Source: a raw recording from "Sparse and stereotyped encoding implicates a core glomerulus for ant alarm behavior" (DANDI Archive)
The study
The authors image odour-evoked calcium responses in the antennal lobe, the first smell centre of the brain, in living clonal raider ants (Ooceraea biroi). They ask how alarm pheromones are represented across its glomeruli, and how alike this is between individuals.

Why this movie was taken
It is one of many recordings in which ants received an alarm pheromone, a general odorant or paraffin oil (negative control). Here a 60-day-old worker gets a general odorant, 48% isopropanol, from 2.3 to 7.3 s; the same ant has another isopropanol recording. GCaMP6s is in olfactory sensory neurons (ObirOrco-QF2, 15xQUAS-GCaMP6s); their axons end in glomeruli, which brighten as calcium rises. Right lobe, nominally up lateral, right anterior, but the picture may be rotated or mirrored. Two-photon, 0.83 volumes/s, 40 frames, 0 to 47.18 s; 0.385 µm pixels. Both panels combine 8 of 33 planes (35-140 µm deep, 15 µm apart), so depths overlap and some tissue is skipped. Left: fluorescence, dim planes brightened. Right: largest dF/F against the first two volumes, black 0% or less, white +340%; falls are hidden. Sideways shifts were corrected per plane, bleaching was not; movement or depth drift can cause speckle, patches or bright edges.

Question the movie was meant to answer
Does fluorescence in the antennal lobe change around the isopropanol stimulus and, if so, where, when and for how long?

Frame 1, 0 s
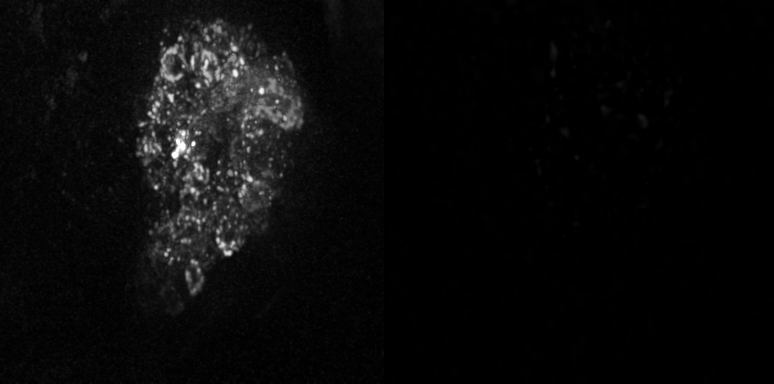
The ant's olfactory sensory neurons carry smell information from the antenna into this right antennal lobe. In insects, each of these neurons typically expresses one odorant receptor together with the co-receptor Orco, and neurons sharing a receptor send their axons to the same glomerulus, where they synapse onto projection neurons and local interneurons. Clonal raider ants have roughly 500 glomeruli, so an odour is represented by which ones become active. GCaMP6s sits only in the Orco-positive sensory neurons, so it reports calcium in their axons and terminals, not the output of the lobe. The isopropanol pulse, due at 2.3 s, will test which receptor classes, if any, this odour drives, and for how long.

For now the lobe is at rest in clean air. Resting GCaMP6s outlines several glomeruli as rings with dim cores, as expected if sensory axons end mainly in the glomerular rim, as in other Hymenoptera. Brightness here mixes indicator amount, axon density and resting calcium, so the brightest cluster need not be active; the many bright puncta may be axonal swellings or autofluorescent granules. The dF/F map is almost empty, partly by construction because this volume helps set the baseline, and its few faint specks probably reflect noise or slight motion.

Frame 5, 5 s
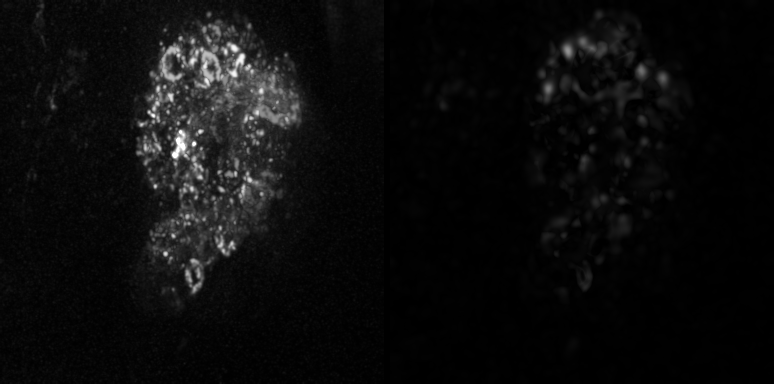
The lobe leaves its resting state within the volume starting about 2.4 s, just as the isopropanol pulse begins, but how much of this is sensory neuron calcium is unclear. Small dF/F patches appear together along the lateral margin and more faintly throughout the lobe. In that same volume several resting glomerular rims look different, some sharper and others fragmented, and strands outside the lobe come into view. The tissue therefore probably shifted in depth, perhaps because the ant moved or the airflow changed.

Several lateral patches persist at the same sites and are stronger by 5 s, as would happen if calcium were building in the terminals of a few receptor classes during the odour. Further displacement could do the same, especially at the lobe's edge. A more central patch peaks in the 4 s volume and largely fades by 5 s while odour is still on, so it is a weak candidate for a sustained response.

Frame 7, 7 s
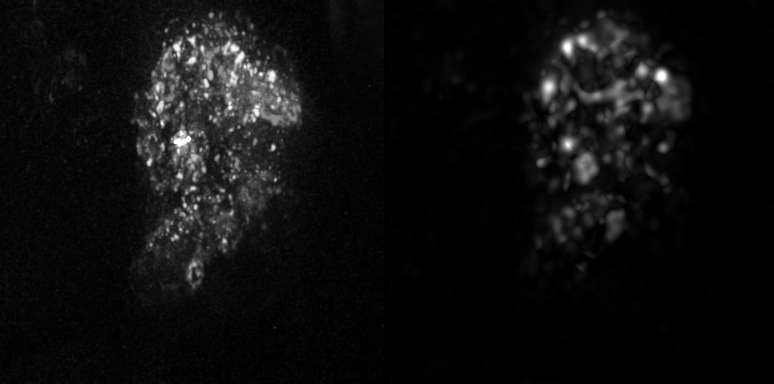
The sensory neurons show a possible response on the lateral side, but tissue movement accounts for an unknown share of the wider jump. On the medial rim of the more posterior of the two lateral ringed glomeruli, dF/F climbs volume by volume with odour on, from about 20% at 4 s and 35% at 5 s to 70% at 6 s. The ring keeps its outline at 5 and 6 s and looks brighter than at rest, as expected if calcium is accumulating in the axon terminals of one receptor class. A compact central patch also brightens between 5 and 6 s and grows at 7 s. However, it is the same site that flared at 4 s and lost more than half its signal at 5 s during the odour, so a glomerulus slipping in and out of the sampled planes explains it at least as well.

The volume starting about 7.3 s, as the pulse ends, is different. dF/F rises abruptly across much of the lobe, while the two prominent lateral rings lose their outlines and the strands outside the lobe fade. The ant's brain has probably shifted in depth again, perhaps with the change in airflow. The lateral spots barely changed from 5 to 6 s and then jumped with this shift, which weakens the earlier idea of steady calcium build-up there. The medial-rim patch reaches nearly 100%, but its last step cannot be separated from the shift.

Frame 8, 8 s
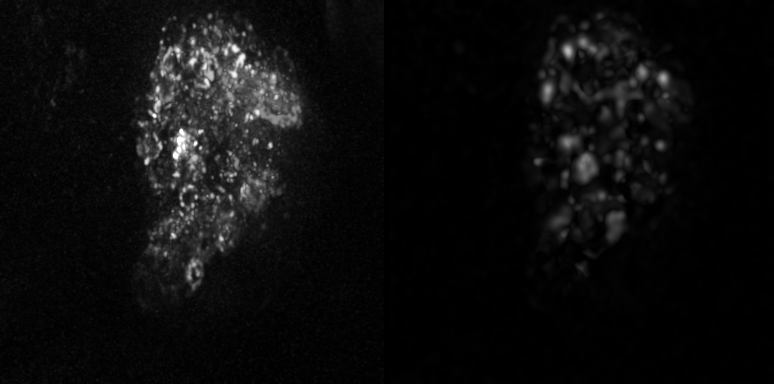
The lobe settles only part of the way back, so what outlasts the odour by about a second need not be sensory neuron calcium. In this volume the two lateral glomerular rims regain their outlines, and a small ring-shaped glomerulus just medial to the central patch becomes distinct, which suggests a position between the resting one and that of 7 s. Much of the 7 s jump shrinks with this movement: the bright lateral spots dim by about a third and the broad patch at the anterior edge nearly disappears. Displacement therefore probably caused much of that jump, although falling calcium after odour offset could contribute.

The compact central patch keeps its place, outline and about four fifths of its brightness, and a weaker patch medial and anterior to it also holds. That could be raised calcium in the axon terminals of one or two receptor classes, since GCaMP6s decays slowly. Because the tissue has not returned to its baseline position, however, partial displacement would also keep both patches bright. The patch on the medial rim of the posterior lateral ring is still about 60% above baseline, so it remains a candidate; a gradual decline there would support it.

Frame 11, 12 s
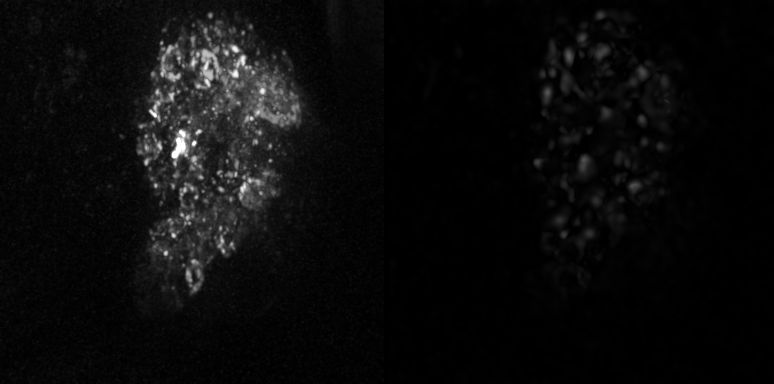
The widespread dF/F signal has mostly gone by 12 s, but its path suggests a brain shifting in depth more than calcium simply being cleared from sensory terminals. The central patch and the one medial and anterior to it dim at 10 s, regain nearly their 8 s strength at 11 s, then drop again with the lateral and anterior patches. The lateral glomerular rims are clearer at 10 and 12 s than at 8 and 11 s, so the tissue probably alternates between two depths. A patch over the brightest resting cluster, just lateral and posterior to the central one, was strong at 7 s, weaker at 8 s and strong again at 10 s, then loses most of its signal within one volume, unlike slow GCaMP6s decay.

The central patch therefore varies with the tissue's position, which makes a single-receptor-class response there doubtful. It still stands out faintly at 12 s, and a residual depth offset could explain that. The patch on the medial rim of the posterior lateral ring behaves differently: it stays near 75% at 10 and 11 s, through both positions, and is still about 40% at 12 s, when the rims are clear again. A slow decline 3 to 5 s after the pulse is what fading calcium in that glomerulus's axon terminals would look like.

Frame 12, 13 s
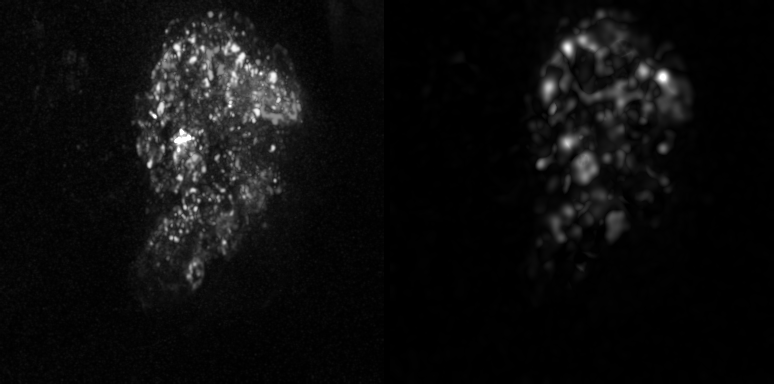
The antennal lobe has probably shifted in depth again, so this sudden return of dF/F, about 6 s after the odour ended, is poor evidence for a new burst of sensory neuron calcium. In a single volume the two lateral glomerular rims lose their outlines, as at 7 s, and a rounded glomerulus near the anterior-medial border also becomes indistinct. Meanwhile the lateral spots, the broad anterior-edge patch and the medial-anterior patch all return together. The patch that flared at 10 s, lateral and posterior to the central one, is back too, where the brightest resting cluster has changed shape, so it is probably that cluster moving.

The central patch grows and now looks lobed with a dimmer core, like a glomerulus outlined by its axon terminals. Its regrowth without odour suggests that much of its signal comes from this glomerulus entering the sampled planes. Spontaneous or lingering activity remains possible, but the case for an isopropanol response here weakens further.

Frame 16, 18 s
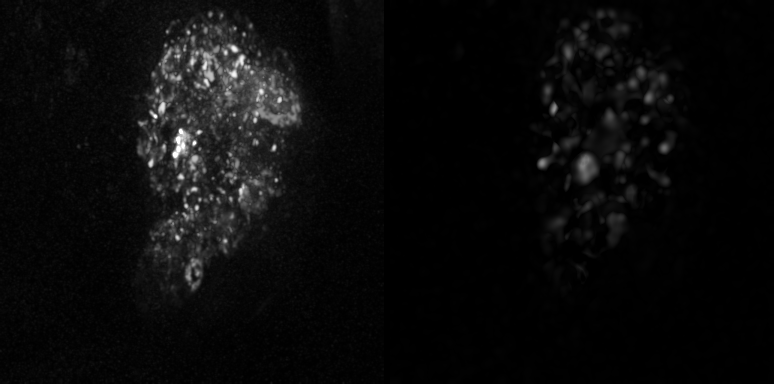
The lobe most likely sits displaced in depth for about 4 s and then moves most of the way back, so most of the dF/F here is probably not sensory neuron calcium. From 13 to 17 s the lateral spots and the bright cluster's patch hold nearly constant and the broad anterior-edge patch strengthens by about half, whereas odour-evoked calcium, long after the pulse, should be declining. All of them collapse within one volume at 18 s, just as the lateral glomerular rims and the rounded anterior-medial glomerulus regain their outlines.

The patch on the medial rim of the posterior lateral ring is the exception. It falls from about 60% at 13 s to 33% at 17 s, before the tissue moves, while the spots beside it stay bright, as a fading odour response in those axon terminals would. The central patch stays nearly as bright through the return, with a more filled core. Small spots at the posterior and anterior edges also persist, so the return is probably incomplete and could account for this. Eleven seconds after odour offset, slow GCaMP6s decay alone is an unlikely explanation for the central patch; continued firing or residual displacement would be needed.

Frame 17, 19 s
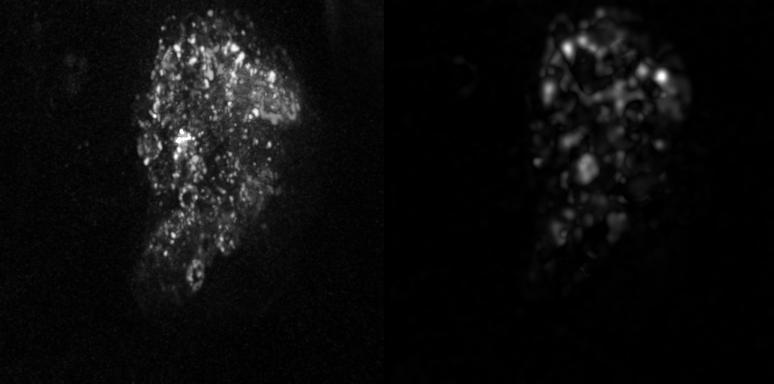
The lobe has most likely slipped back toward its displaced depth after only about one volume, so this wave of dF/F, 12 s after the isopropanol ended, is poor evidence for new sensory neuron firing. The two lateral glomerular rims and the rounded anterior-medial glomerulus blur again, while a small ring-shaped glomerulus just medial to the central patch comes into view and the brightest cluster changes shape. With that, the lateral spots and the anterior-edge patch brighten abruptly, as at 7 and 13 s, and the small posterior- and anterior-edge spots from 18 s fade.

The central patch keeps its place, outline and brightness, as does the weaker medial-anterior one. The tissue now closely resembles its 8 and 11 s position, and the central patch has nearly the same dF/F in all three volumes, about 125 to 135%. Its brightness thus follows position rather than time since the odour, which is not how calcium left over from isopropanol should behave. Lasting activity in those axon terminals is not excluded, but the patch had nearly faded at 12 s and its link to the odour is weak.

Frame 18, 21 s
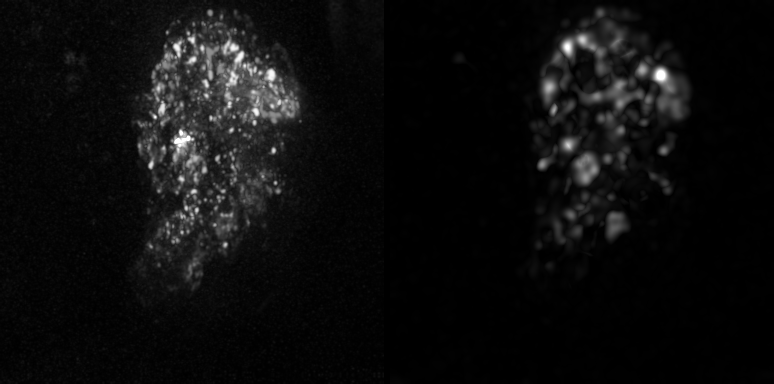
The antennal lobe probably moves further into its displaced depth, about 13 s after the isopropanol ended, so the added dF/F does not show that sensory neurons are firing more. Within one volume the small ring-shaped glomerulus medial to the central patch disappears, and the ringed glomeruli at the posterior edge and far medial end lose their outlines. The anterior-edge patch, the posterior-edge spots and the bright cluster's patch strengthen together, while a chain of spots appears along the anterior margin, which fits tissue entering and leaving the sampled planes.

The central patch enlarges into a lobed glomerulus with a dimmer core, much as at 13 s, and the medial-anterior patch also fills out, where a diffuse glomerulus now shows in the resting anatomy. The medial-anterior patch grows with the anatomical change, which argues against reading it as lasting calcium. Both glomeruli may still hold raised terminal calcium, but depth now accounts for at least part of their signal.

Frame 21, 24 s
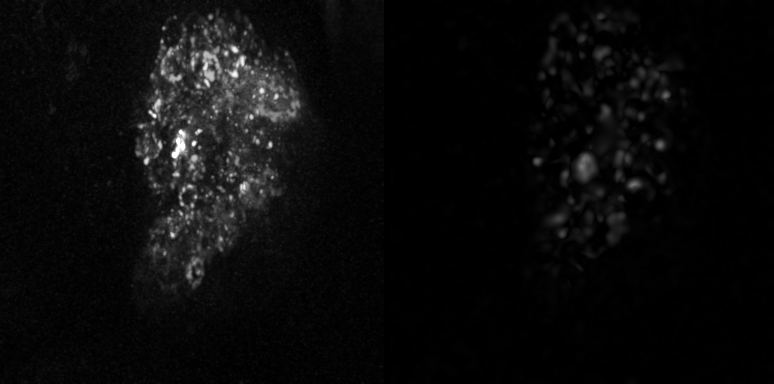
The antennal lobe most likely stays displaced until 23 s and then moves back within one volume, so this steep loss of dF/F is not sensory neurons falling silent. The lateral spots, the anterior-edge patch and the bright cluster's patch hold almost steady from 21 to 23 s, then collapse together at 24 s. The lateral glomerular rims, the small ring medial to the central patch, and the posterior and far-medial rings regain their outlines in the same volume. Calcium clearance from many receptor classes would be more gradual and would not redraw the anatomy.

The central glomerulus again stands out, only somewhat smaller and dimmer, whereas the medial-anterior patch fades markedly, further weakening it as a sign of lasting calcium. Raised calcium in the central glomerulus's axon terminals remains possible, but 17 s after odour offset it would need continued firing. A small crescent appearing by the rounded anterior-medial glomerulus suggests instead that some depth offset remains.

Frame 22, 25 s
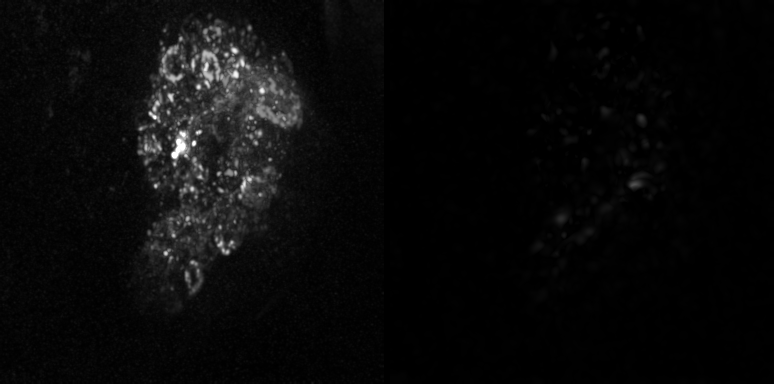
The antennal lobe probably completes most of its return toward its original depth, and nearly all the remaining dF/F goes with it, including the central glomerulus. Its patch, prominent at 24 s, all but vanishes in one 1.2 s volume, along with spots across the lobe. Terminal calcium lingering 17 s after the odour would be unlikely to clear that abruptly through GCaMP6s, and in step with so many other sites. The resting anatomy changes too: the lateral glomerular rims and the far-medial ring sharpen, while the small ring medial to the central patch disappears. The intermediate depth alone can therefore apparently produce the central patch.

A crescent by the rounded anterior-medial glomerulus and a diffuse medial patch remain, probably from slight misalignment. Near the baseline depth, there is little sign of sustained sensory neuron activity now, though falls are hidden. The medial rim of the posterior lateral ring, still raised at 12 s in a similar view, is also back to baseline, so any isopropanol response there has ended.

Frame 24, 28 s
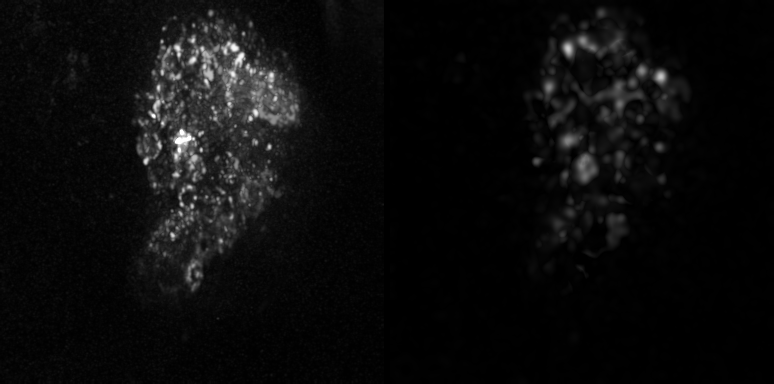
The antennal lobe most likely leaves its near-baseline depth in two steps, so this renewed dF/F, about 20 s after the isopropanol ended, is weak evidence for sensory neurons firing again. At 27 s the lateral glomerular rims are still clear, but the small ring-shaped glomerulus medial to the central patch returns and the crescent by the rounded anterior-medial glomerulus goes. By 28 s the lateral rims and that rounded glomerulus blur, while the lateral spots, the bright cluster's patch and the medial-anterior patch strengthen together.

The 27 s volume works as a control, because its anatomy closely repeats that seen during the odour, from 2 to 6 s. The central patch returns as a compact spot of about 50%, within the 30 to 80% it flickered through during the pulse, so a small depth shift is enough to explain it. The lateral spots come back too, but at less than half their 5 to 6 s strength. The medial rim of the posterior lateral ring stays near baseline, about 4%, compared with 35 to 70% at 5 and 6 s. A weak isopropanol response in the axon terminals of that lateral glomerulus therefore becomes more likely, whereas the central one loses its claim to one.

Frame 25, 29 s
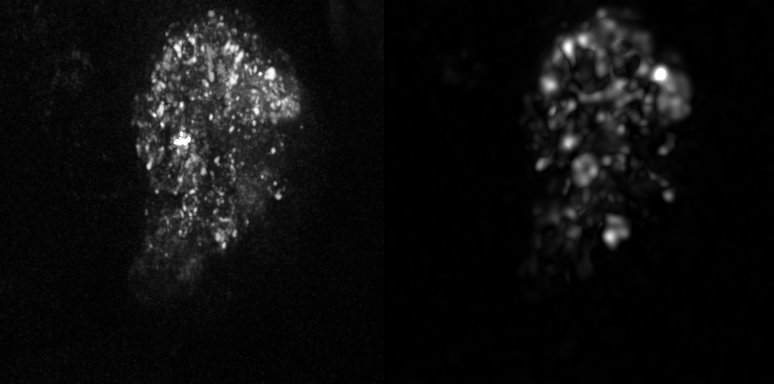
The antennal lobe most likely slides further into its displaced depth, about 22 s after the isopropanol ended, so this added dF/F does not show a second round of sensory neuron firing. Within one volume, the ringed glomerulus at the posterior edge and the one at the far medial end lose their outlines, and the small ring medial to the central patch disappears. The lateral spots, the broad anterior-edge patch and the anterior-margin chain strengthen together, nearly repeating the 21 s pattern. Such recurrence without odour fits the same tissue re-entering the sampled planes, perhaps through the ant's own head or gut movements.

The medial-anterior patch gains most at one corner, where a cluster of bright puncta newly appears in the resting anatomy, so axonal swellings there have probably moved into view. The central glomerulus changes little, still lobed around a dimmer core. That layout suits axon terminals concentrated in its rim, but does not establish raised calcium.

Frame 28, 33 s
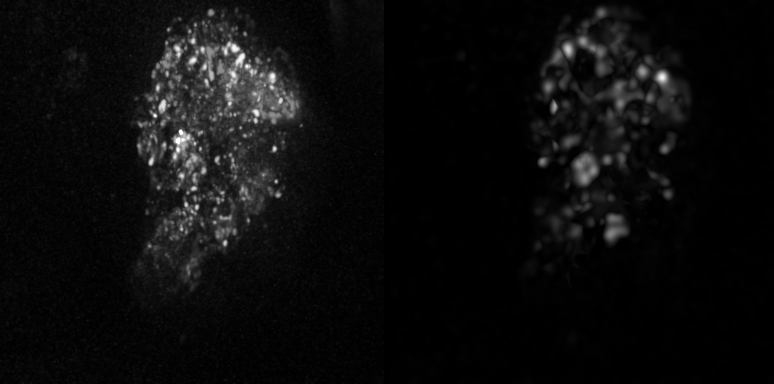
The antennal lobe most likely holds its displaced depth until 31 s, with a brief partial slip at 30 s, and then moves part of the way back by 33 s. The loss of dF/F about 25 s after the isopropanol ended therefore does not show sensory neurons falling silent. The broad anterior-edge patch loses nearly half its signal at 30 s and the lateral spots dim, both recover much of it at 31 s, and then they drop within one volume. The bright cluster's patch does not share the dip, holding or growing until 31 s, but it falls by more than half at 33 s. Meanwhile the brightest cluster breaks into scattered puncta, the ringed glomerulus at the posterior edge regains its outline, and texture returns around the rounded anterior-medial glomerulus. Decaying calcium would not produce that dip and recovery or redraw the anatomy.

The central glomerulus barely changes, still lobed around a dimmer core, and the medial-anterior patch loses mainly the corner brightness that appeared with the puncta at 29 s. Surviving a partial return matches the intermediate depth seen at 24 and 27 s, so it adds little evidence for lasting calcium in their axon terminals.

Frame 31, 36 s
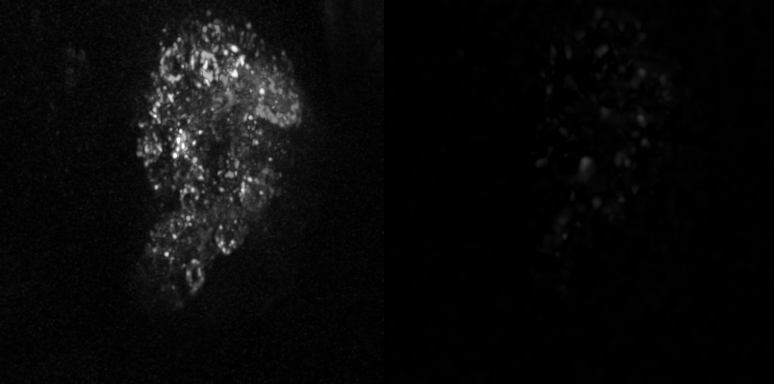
The antennal lobe most likely slips back into its displaced depth at 34 s, stays there through 35 s, then returns close to its original depth within one volume. The near-total loss of dF/F about 29 s after the isopropanol ended is therefore unlikely to be sensory axon terminals clearing calcium. At 34 s the lateral spots, the anterior-edge patch and the bright cluster's patch strengthen as that cluster becomes compact again. At 36 s they collapse together, while the lateral glomerular rims, the far-medial ring and the rounded anterior-medial glomerulus regain their outlines.

The central and medial-anterior glomeruli, which survived the partial return at 33 s, now drop too. The medial-anterior patch disappears, and the central one leaves only a small, faint remnant. That repeats the 25 s result: near the baseline depth, there is little sign of lasting raised calcium in either glomerulus. The remnant could be slight misalignment or weak remaining activity, and bleaching could hide a small rise.

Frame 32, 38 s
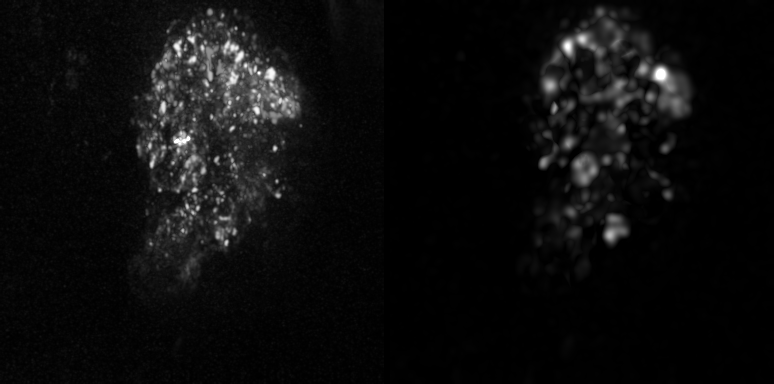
The antennal lobe most likely slips straight back into its displaced depth within one volume, so this burst of dF/F, about 30 s after the isopropanol ended, is weak evidence for renewed sensory neuron firing. The lateral glomerular rims, the posterior-edge and far-medial rings and the rounded anterior-medial glomerulus all lose their outlines together, and the brightest cluster becomes compact. The lateral spots, anterior-edge patch and central glomerulus return at their familiar sites, as at 21 and 29 s. Many receptor classes firing together could raise dF/F this fast, but would not erase resting rims.

The strongest spot, at the anterior edge, coincides with a bright punctum not evident there at 36 s, probably an axonal swelling or granule entering the sampled planes. The medial-anterior patch returns as a few lobes where a ringed glomerulus has given way to clustered puncta. The central glomerulus again has a dim core, fitting rim-concentrated terminals, though some spontaneous calcium in them cannot be excluded.

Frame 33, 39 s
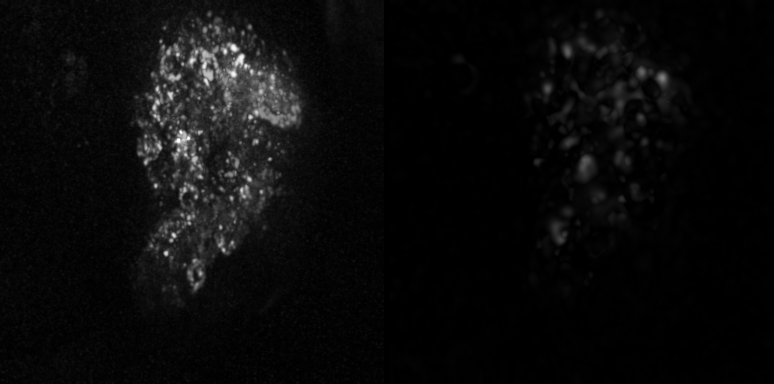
The antennal lobe most likely returns most of the way toward its original depth within one volume, about 32 s after the isopropanol ended, so this broad loss of dF/F does not show sensory neurons falling silent. The lateral glomerular rims and the posterior-edge and far-medial rings regain their outlines as the anterior-edge patch and lateral spots dim. The small ring medial to the central patch is also back, marking the intermediate depth seen at 24 and 27 s rather than a full return.

The central glomerulus again survives at this depth, smaller, dimmer and with a more filled core, while the medial-anterior patch disappears. That now-familiar combination adds little evidence for lasting calcium in its axon terminals. A hooked patch newly appears at the posterior-medial side, where resting puncta are also bright. Axonal swellings entering the sampled planes probably explain it, though weak spontaneous activity there cannot be excluded.

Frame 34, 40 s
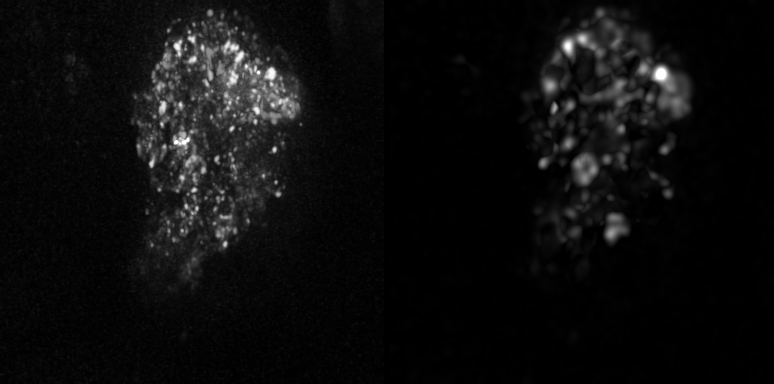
The antennal lobe most likely drops back into its displaced depth within one volume, about 33 s after the isopropanol ended, so this surge of dF/F is poor evidence that sensory neurons are firing again. The lateral glomerular rims, the posterior-edge and far-medial rings, and the small ring medial to the central patch lose their outlines together. As at 38 s, the bright punctum at the anterior edge reappears under the strongest dF/F spot, and the anterior-edge patch and anterior-margin chain return with it.

The hooked posterior-medial patch largely vanishes after one volume, supporting axonal swellings passing through the sampled planes rather than spontaneous firing with slow GCaMP6s decay. The central glomerulus enlarges again into lobes around a dim core, and the medial-anterior patch returns where puncta cluster. Both look like terminal-rich neuropil coming into view, although some raised calcium in those axon terminals cannot be excluded.

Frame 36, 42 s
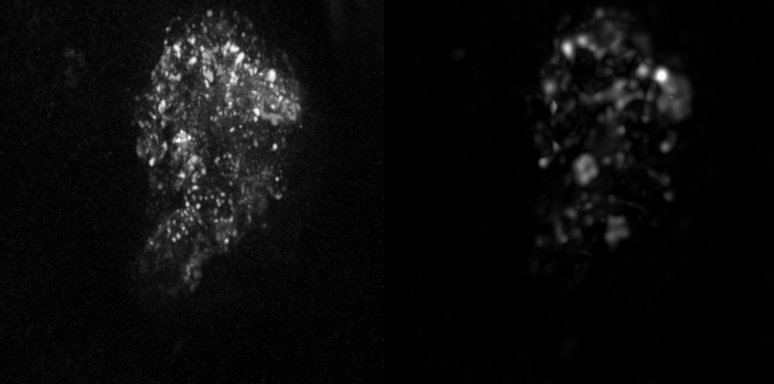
The antennal lobe most likely holds its displaced depth through 41 s, when almost nothing changes, then slips part of the way back within one volume at 42 s. The loss of dF/F about 35 s after the isopropanol ended is therefore unlikely to be calcium clearing from sensory axon terminals. The bright cluster's patch, lateral and posterior to the central glomerulus, nearly disappears as that cluster loosens, and many small spots along the posterior side fade. Meanwhile the ringed glomerulus at the posterior edge and the far-medial outlines reappear.

The anterior-edge punctum and its broad patch stay, only slightly dimmer, so the return is incomplete, much as at 33 s. The central glomerulus keeps its size and most of its brightness, with a more filled core, while the medial-anterior patch dims. Their different losses probably reflect how far each glomerulus extends in depth, though some raised calcium in the central one's terminals cannot be excluded.

